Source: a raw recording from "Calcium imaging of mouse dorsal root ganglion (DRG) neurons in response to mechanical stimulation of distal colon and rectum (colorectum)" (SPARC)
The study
The authors removed mouse colorectum with its spinal nerves and T12 to S1 dorsal root ganglia (DRG), kept them in 32–34°C Krebs solution, and stimulated the colorectum mechanically (distension, mucosal shear) and then chemically, to find which DRG neurons respond and where they lie.

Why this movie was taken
It is one of many recordings made to survey ganglia and stimuli, and was not chosen for what it shows. It films the S1 ganglion of mouse 20201008 (saline group). The file name indicates graded colorectal distension (15 to 60 mmHg). VGLUT2 neurons express GCaMP6f (brighter when calcium rises); only a small share of a ganglion's neurons serve the colon. Left: widefield fluorescence, reduced in size. Right: the same field aligned, showing local rise over baseline relative to surroundings (black none, white 9%), lightly smoothed; it hides whole-field changes, and focus shifts, movement or debris can light it up. Rings or crescents there during tissue shifts are probably dust on the optics. 175 frames, one kept in 7 of 1225, so brief events can be missed. Frame times, stimulus onsets and scale are not recorded.

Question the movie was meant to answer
Do any neurons in this ganglion change their calcium signal during colorectal distension, and if so, which, where and when?

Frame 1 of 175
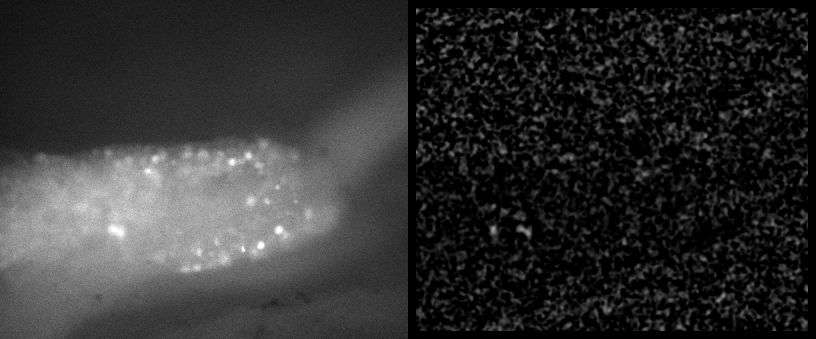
The S1 ganglion holds the cell bodies of sensory neurons, each with one axon that splits into a branch to the periphery and a branch to the spinal cord. Through the attached nerves, a small share of these neurons supply the colorectum. Stretching the gut wall should open mechanosensitive channels in their endings and send spikes past the ganglion. Where spikes invade the soma, voltage-gated calcium channels open and GCaMP6f brightens, typically within a fraction of a second and fading over a second or so. Graded distension therefore asks which somata report stretch, and whether low or only noxious pressures recruit them.

The ganglion looks mostly quiet now. Round somata stand out along both flanks and near the tapered end, while the paler core is probably largely axon bundles, the usual DRG layout. Their steady brightness is not evidence of firing, since it also depends on GCaMP expression, depth and cell health. The rise map is nearly all noise, except for two small faint patches at and beside the bright soma cluster away from the tapered end. These could be slightly raised calcium or a small shift of a bright cell; one frame cannot decide, nor link them to distension.

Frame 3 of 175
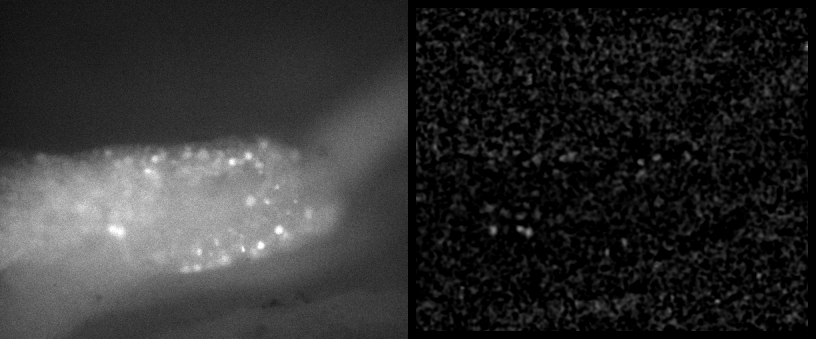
No neuron in the ganglion shows a clear calcium transient over this interval. The two faint patches at and beside the bright soma cluster are still there at similar strength, and several weaker ones now show at somata along the opposite flank, including the pair of bright cells nearer the tapered end. These probably did not switch on: the noise around them dropped after the first frame, so weak signals already present would become visible.

Frames are spaced seven apart, so a steady signal could mean sustained firing or a slightly raised resting calcium. However, the rises are only a few percent and shared by several bright, scattered cells, while the somata look unchanged in the fluorescence image. Slow bleaching, a small focus difference or gradual calcium drift relative to baseline would fit as well. With no stimulus mark, nothing here can be tied to distension, and these cells serve best as a reference for later rises.

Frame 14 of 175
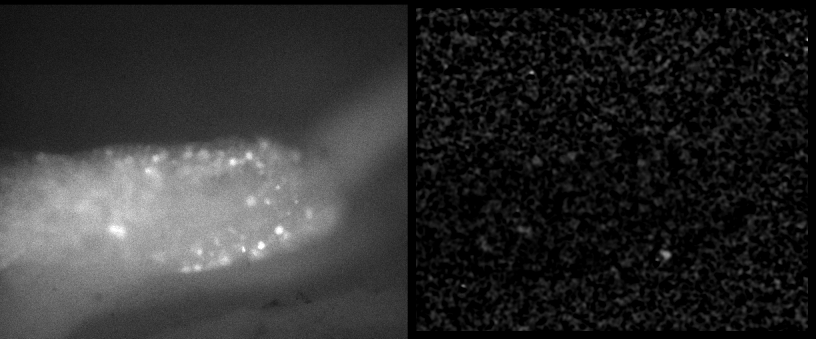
Two neighbouring neurons are probably starting to raise their calcium on the flank near the tapered end, just outside a steady bright soma. A broad, faint signal appears there around frame 10, and by frame 14 it is the strongest compact patch in the ganglion, at about 4% over baseline. It is wide enough to cover two touching somata. A climb over several kept frames would suit repeated spikes loading the somata with calcium faster than pumps clear it.

The ganglion shifted at about frame 8, exposing the dust mark in the cell-free background. A small companion spot beside the active pair appears with that shift and then holds level, so it is probably displacement, not a third cell. The pair instead starts about two kept frames after the shift and keeps rising while the tissue holds still, and the bright soma next to it does not brighten. That favours calcium, although focus cannot be excluded from one rise.

The earlier patches at the bright cluster faded around the shift, which favours position or focus over sustained firing. The shift might come from gut distension pulling on the nerves, but no stimulus mark confirms this.

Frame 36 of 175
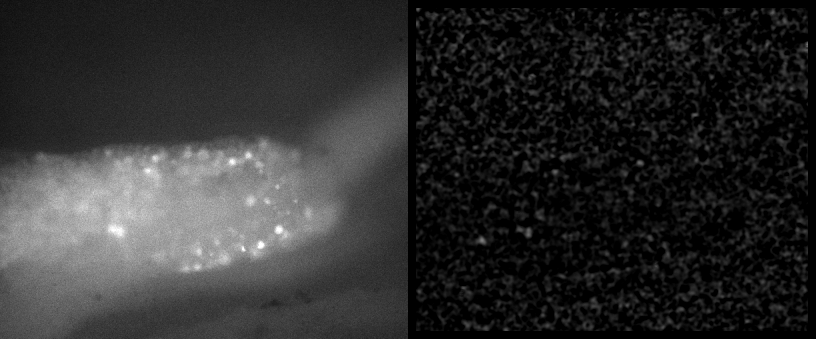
The active spot now separates into two neighbouring neurons with different firing patterns. The one directly outside the steady bright soma is transient: it peaks around frame 18 near the top of the map's range and is nearly back to rest by 24. Its neighbour, slightly farther from the tapered end, is sustained: it holds a moderate rise of about 4% from roughly 20 to 32, with no large peak, and is at rest by 35. The transient cell probably fires a burst and adapts, while the sustained cell keeps spiking at a low rate.

The tissue held its displaced position from frame 8 to 31 and moved back over 32 to 33. The transient cell falls during that hold, so displacement does not explain its decline. The sustained cell falls as the tissue returns, so position could contribute to its offset. The transient cell flares again at 31 to 32. That could be a short burst on pressure release, but it coincides with the movement and is less certain.

The bright cluster's faint patch returns as the tissue moves back, which again suggests position. The patch beside it is not the frame 1 spot: it lies elsewhere and has built up since the twenties without a clear peak. Colonic origin remains unproven.

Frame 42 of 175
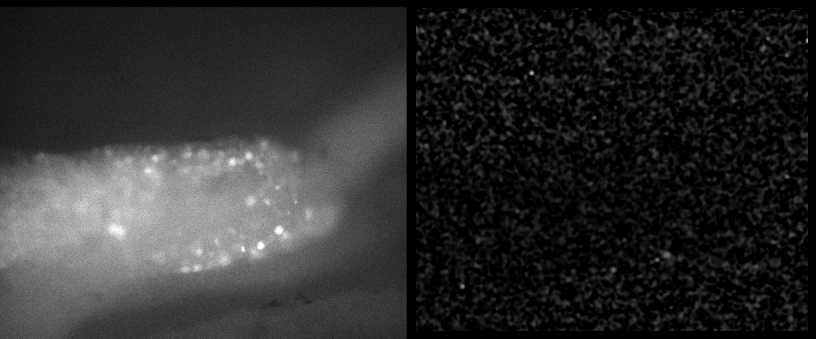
The two neighbours outside the steady bright soma may be starting to fire again. A faint patch covers both at frame 42, stronger so far over the transient cell, after near-rest from 37 to 40. It is weaker than the first peak and seen only at its start, so it is not yet a firm event.

The ganglion began shifting again around frames 40 to 41, and dust marks have returned in the cell-free background. This shift is larger than the first, by roughly half. The first rise also followed a shift within two or three kept frames. This repeat would fit gut distension that both tugs the nerves and excites stretch-sensitive afferents, but it equally revives movement or focus as the cause.

The patches at and beside the bright cluster hold through about frame 39 and fade as the shift begins, as does one at a bright soma on the opposite flank. This again suggests position rather than firing. A weak patch farther along the active flank spans 40 to 42 without a peak.

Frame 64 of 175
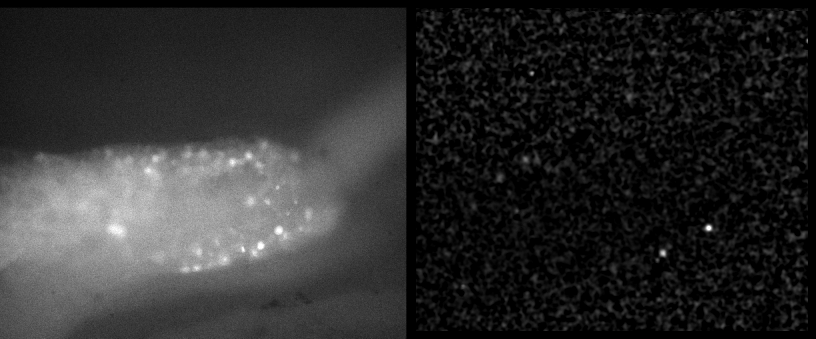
A third neuron has now very likely joined the pair outside the steady bright soma. Within the pair, the transient cell bursts over 42 to 52 and drops near rest by 54, with only a weak flicker near 59. The sustained cell climbs to about 7% by 46 and stays there through 63, well above its first response. Spikes in it probably arrive often enough to keep calcium entry ahead of clearance, while its neighbour adapts.

The third cell, a dim soma nearer the tapered end, stirs at 54 to 56, climbs from 57 and is near the top of the map's range from 60. The tissue was already displaced and held still as it rose, so a new shift is an unlikely cause.

This cell was silent in the first displaced period. With a larger shift now, probably a higher pressure, it could be a higher-threshold afferent, although its start about 16 kept frames after the shift suggests slow recruitment. Two weak patches toward the wide end also appear. One, toward the core, peaks at 57 to 59; the other, on the opposite flank, builds gradually to about 3% at 64. They might be deeper neurons but are not yet firm.

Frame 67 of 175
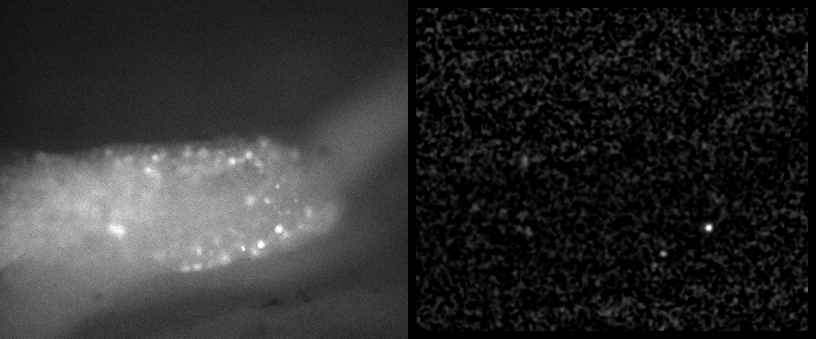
The active neurons are now parting ways. The one nearer the tapered end holds its calcium near the top of the map's range through 67, while the sustained cell beside the steady bright soma falls from about 7% at 62 to under 4% at 67. In the first, spikes probably still arrive often enough to offset clearance, or its calcium is cleared slowly. In the sustained cell, firing has probably slowed or stopped, letting pumps bring calcium down. Its transient neighbour is already at rest.

The tissue also moved back between 64 and 65, when the background dust mark vanished. The sustained cell's fall could partly reflect that movement, but the tapered-end cell's steady signal through the same shift favours real calcium there.

If the shift marked pressure release, a simple higher-threshold afferent should quiet first, so a plain threshold difference does not explain the order. Adaptation in one cell or afterdischarge in the other would also fit. Of the weak patches toward the wide end, the one nearer the core fades, while the one on the opposite flank stays near 3% through the shift, which favours a real but weak signal.

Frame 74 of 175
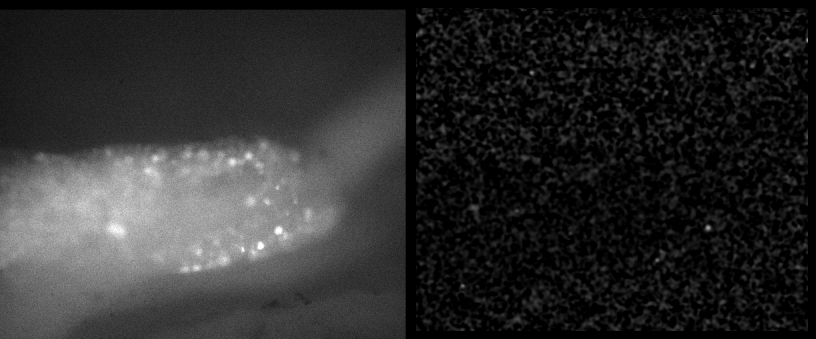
The neuron nearer the tapered end is losing calcium but has not returned to rest. Its signal stays strong at frame 68, then weakens through 69 to 73, and at 74 it still holds about half its peak. Most of this fall comes before the ganglion shifts again at about 73 to 74, so a real drop in calcium is more likely than movement. It could reflect slowing spike output or simply pumps clearing calcium after the last spikes. In a similar preparation, GCaMP6f in ganglion somata usually recovers within 1 to 2 seconds [PMC6513768].

The sustained cell beside the steady bright soma is at baseline from about frame 70. A thin streak there at 74 coincides with the new shift and a fresh dust speck in the cell-free background, so it is not yet a response. The opposite-flank patch also sank to near baseline by 70 to 72 in still tissue, as falling calcium would. A patch deep in the wide end stays weak, without a clear peak.

Earlier rises followed shifts within a few kept frames, so the next frames test that link.

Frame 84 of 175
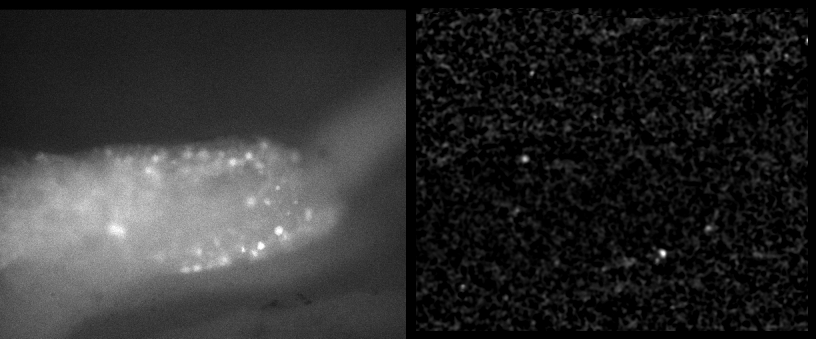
The pair outside the steady bright soma has very likely resumed firing with the third tissue shift. The sustained cell is near baseline at 73, strong by 75 to 76 and near the top of the map's range from 77 to 84. Its transient neighbour rises more weakly, peaks around 79 and is near rest by 84. The tissue holds still meanwhile, so one cell decaying beside the other's plateau cannot be a movement effect on both.

The frame 74 test therefore supports the link: shifts near 8, 41 and 74 were each followed by rises in this pair within about three kept frames. Each shift is also larger than the last, roughly 1 to 1.6 to 2 in relative size. Even spacing and growing size suggest successive, stronger distensions.

The neuron nearer the tapered end never reached rest: it holds at about half its earlier peak from 75 to 84. The patch on the opposite flank, toward the wide end, returns from 74 and grows to about 5% by 83. It lies where a weak signal rose late in the previous displaced period, so it is probably a fourth neuron rather than dust. A broad patch deeper in the wide end shows briefly at 75 to 76.

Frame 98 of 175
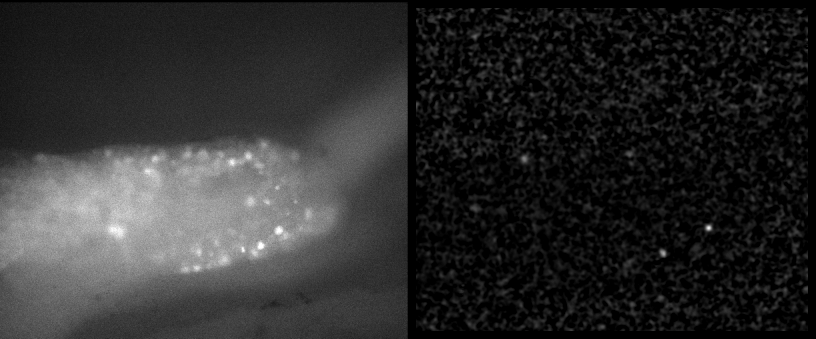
Two flank neurons are still firing when the third displaced period ends, which strengthens the case for stretch-driven activity. The sustained cell beside the steady bright soma fluctuates but stays raised through 97, then drops to about half by 98. The neuron nearer the tapered end has stayed raised throughout, at about half its earlier peak, and climbs modestly to peaks near 93 and 97. So this is continuing activity that strengthens, not a new late start. The transient cell shows only a small bump near 89 to 90.

The ganglion moves back between 96 and 98. As at 64 to 65, the sustained cell falls with this return while the tapered-end cell outlasts it. Shifts near 8, 41 and 74 and returns near 32, 65 and 98 look like evenly timed pressure steps, each held about 24 kept frames, although no stimulus mark confirms this.

The opposite-flank patch weakened at 89 to 91 while the tissue was still, recovered partly and survived the return. That favours a neuron over dust. A broad wide-end patch at 94 to 98 lies where one showed at 75 to 76. It may be a deeper neuron firing weakly, without an obvious link to the shifts.

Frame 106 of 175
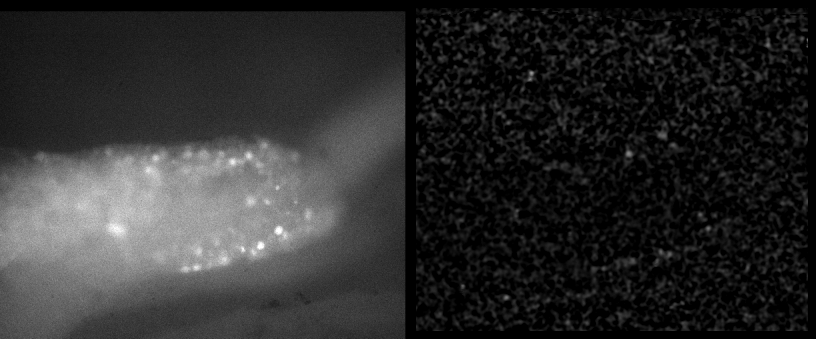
The flank neurons have now returned to rest or close to it. The sustained cell beside the steady bright soma is nearly gone by frame 101. The cell nearer the tapered end stays strong through 101, fades over 102 to 104 and is close to baseline at 105, its first return there since it began firing around frame 57. Spikes have probably stopped and pumps are clearing the calcium. The tissue stayed fairly still until 104, so movement does not explain most of this later fall.

The opposite-flank patch also fades, from 101 to about 103, without a shift. That further favours a weaker neuron over dust, and one that shares the tapered-end cell's offset.

The ganglion shifts again at 105 to 106, with new specks in the cell-free background, and this shift is the largest so far. Shifts near 8, 41, 74 and 106 are almost evenly spaced and grow each time, as stepped pressures from a timed stimulus would produce. Fresh faint patches beside bright opposite-flank somata accompany this shift, so they are not yet responses; none of the main neurons has clearly risen again.

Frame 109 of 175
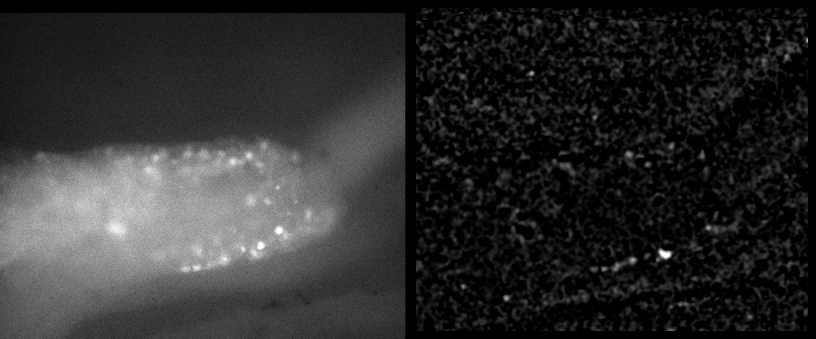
The pair outside the steady bright soma has very likely begun a fourth response, now with both cells strong. The transient cell jumps by 107 to the top of the map's range at 108, its strongest burst yet. The sustained cell, slightly farther from the tapered end, climbs alongside it through 109. The crescent-like patch beside the bright soma is these two touching somata lighting together. Spikes are probably loading both faster than pumps clear the calcium.

The pair has started within about three kept frames of every shift, but the rises have steepened. The transient cell peaked about ten kept frames after the first shift, five after the second and third, and two after this one. A stretch-sensitive afferent reaching threshold sooner as pressure steps rise would behave this way, although pressure is not recorded and sensitization could do the same.

Movement adds to the picture: weak patches line the same flank farther from the tapered end, an irregular rim surrounds the bright cluster, and the nerve's edge shows faintly. These shared, dim changes look like displacement or focus, not recruitment. The neuron nearer the tapered end is rising again too, to about half its earlier peak, but is not yet steady.

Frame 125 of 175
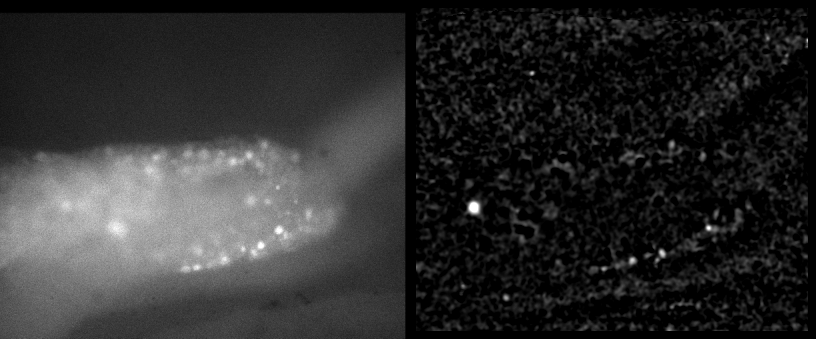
A neuron deep in the wide end has fired strongly. Its soma shows a weak bout at 111 to 113, is silent by 118 to 120, reappears at 122 and is at the top of the map's range from 123 to 125, when it also emerges in the fluorescence image. It lies where weak patches flared before, so brief bursts probably load it intermittently. The background marks hold steady, so a shift cannot explain the rise. It could be a high-threshold afferent or a spontaneously active cell with another target.

The neuron nearer the tapered end has very likely rejoined. From about half its peak at 109 to 110 it climbs to near the top of the map's range by 114 and stays there, with a dip near 118, while the tissue holds still.

The transient cell beside the steady bright soma stays strong through 112 and is near rest by 115 to 117 in the same still tissue. That supports real calcium and adaptation. Its sustained neighbour keeps a strong signal, but other flank somata now show nearly as large a displacement effect, so this plateau cannot be trusted as firing. The remaining faint row along that flank still looks like displacement.

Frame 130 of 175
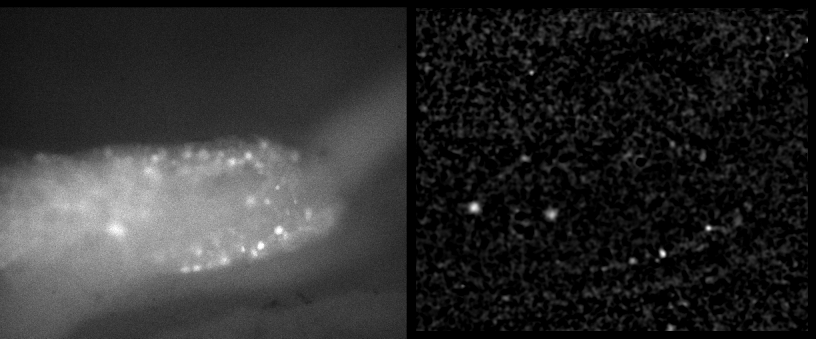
The first wide-end neuron is winding down while a second one nearby is switching on. The first holds near the top of the map's range through frame 127, then weakens over 128 to 130 and sinks back into the ganglion's glow in the fluorescence image. Its fall starts before any shift, so spikes have probably slowed and pumps are clearing calcium. The second, a softer patch nearer the bright cluster, is faint from 125, firmer by 129 and clear at 130. Its rise also begins before the tissue moves. Its blur suggests a deeper neuron, but one strong frame is not yet a firm response.

The ganglion starts moving back at 130, when the cluster's rim, the nerve's edge and most of the flank row fade together, confirming displacement. This return fits the even spacing of those near 32, 65 and 98. The sustained cell's patch beside the steady bright soma is still present, but the tissue is only halfway back, so its calcium cannot yet be judged. The neuron nearer the tapered end stays strong through 129 and begins to weaken at 130. Activity around a presumed pressure release could be an off-response, afterdischarge or spontaneous firing.

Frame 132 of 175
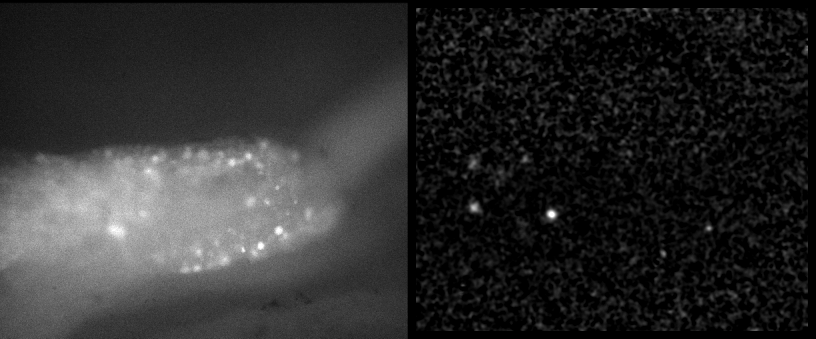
The second wide-end neuron, the one nearer the bright cluster, has very likely fired. Its soft signal at frame 130 is near the top of the map's range by 131 and stays there at 132, and its soma now emerges in the fluorescence image. It began to rise before the tissue moved and climbs most steeply during the return shift, so a burst at presumed pressure release is possible, on top of earlier weak firing.

The first wide-end neuron, farther toward the wide end, keeps dimming over 131 and 132. Its signal survives the return shift, which supports real calcium, now probably being cleared. A diffuse patch nearby, closer to the opposite flank, grows over 131 to 132 and may be another deep neuron, but it is still weak.

The sustained cell beside the steady bright soma and the neuron nearer the tapered end both fade as the background specks vanish. The tapered-end cell still holds about half its peak at 132 with the tissue almost back, so some of its calcium is real; for the sustained cell, stopped firing and repositioning cannot be separated. The second wide-end neuron's timing fits an off-response or a chance burst better than simple stretch coding.

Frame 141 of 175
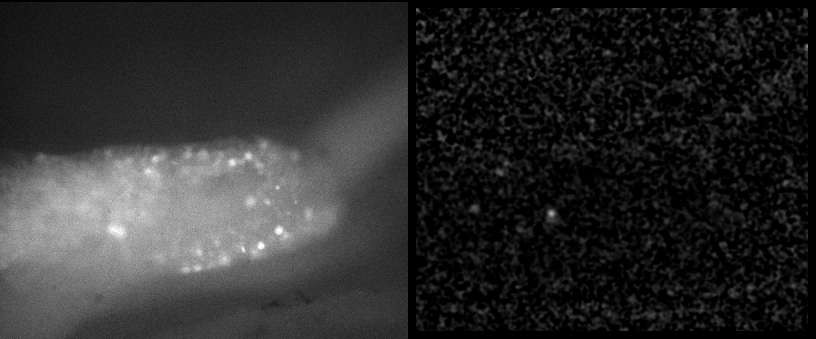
The wide-end neuron nearest the bright cluster is now returning toward rest. It holds at the top of the map's range through frame 136, then weakens over 137 to 141 to about half as its soma fades back into the ganglion's glow in the fluorescence image. The tissue stays still, so calcium is probably falling as firing slows and pumps catch up. The farther wide-end neuron is ahead of it, down to about 2% by 138 to 140 but not gone. The diffuse patch toward the opposite flank peaks at 133 and fades to a trace by 138. Their separate time courses favour real but weak calcium in deeper cells over one shared focus drift.

The sustained cell beside the steady bright soma fades out by about 135. The neuron nearer the tapered end declines gradually and reaches rest around 139. Because the tissue is still, that slow tail is real calcium being cleared, and it again outlasts the return.

Even spacing predicted another shift near 138, but none appears by 141. Four displaced periods of growing size would suit four pressure steps, such as 15, 30, 45 and 60 mmHg, so the series may be over. The faint glow at the bright cluster over 137 to 139 is probably position or focus again.

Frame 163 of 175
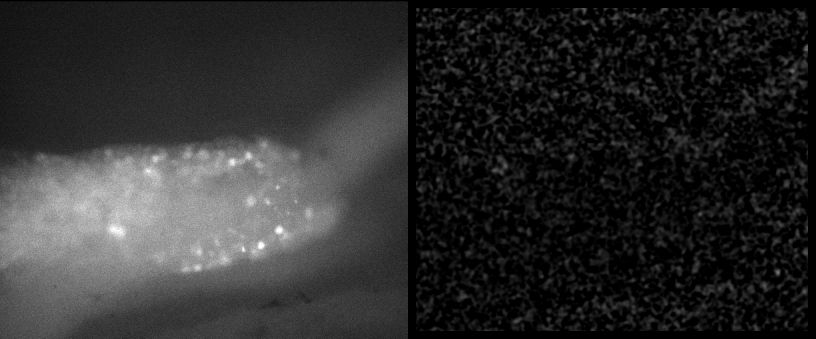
The ganglion goes quiet, as expected if its input has stopped. The wide-end neuron nearest the bright cluster finishes recovering: still about half-raised at frame 141, weak at 145 and nearly lost in noise by 150, with no tissue shift. Firing has probably ceased and pumps have restored resting calcium, and this full reversal argues against lasting calcium overload from damage. The farther wide-end neuron makes one more small rise, from about 2% at 140 to 4% at 143, and is gone by about 151. It probably fired a last brief burst with the tissue at rest, so not all its activity depends on displacement.

The flank neurons stay silent, and no shift appears by 163, well past the expected time near 138. That supports a series of four stimuli with flank activity confined to it and its immediate aftermath, although a movement artefact would also vanish in still tissue. The farther wide-end neuron's repeated bouts, the last after the series ended, favour intermittent firing over pressure coding. The nearer one fired once, so a decaying after-response or coincidence both remain open. Faint glow near the opposite flank only flickers, so it is not a response.

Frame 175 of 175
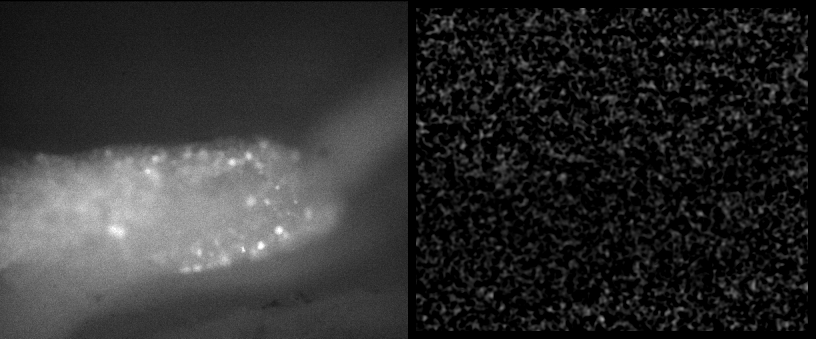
The ganglion stays at rest to the end of the recording: no neuron shows a clear calcium rise and no tissue shift appears. Faint glow toward the opposite flank, including one small weak spot near its somata, only flickers without a peak. The slightly coarser noise at 175 covers the whole field, so it is not activity.

The long silence suggests that little spontaneous firing reaches these somata, although brief single spikes could be missed. So the answer is a probable yes for a few cells. The best candidates are two touching neurons beside the steady bright soma, one transient and one sustained, which rose after each of four tissue shifts. The neuron nearer the tapered end was silent in the first and active in the other three. An opposite-flank cell rose weakly in the second and more clearly in the third. The nearer wide-end cell fired once around the last return, while the farther one fired in several bouts. The shifts grew stepwise, as stronger distensions would make them. Stretch-driven firing fits the flank neurons best. Movement still contaminates the sustained cell in the last period, and without pressure marks neither colonic origin nor threshold can be established.

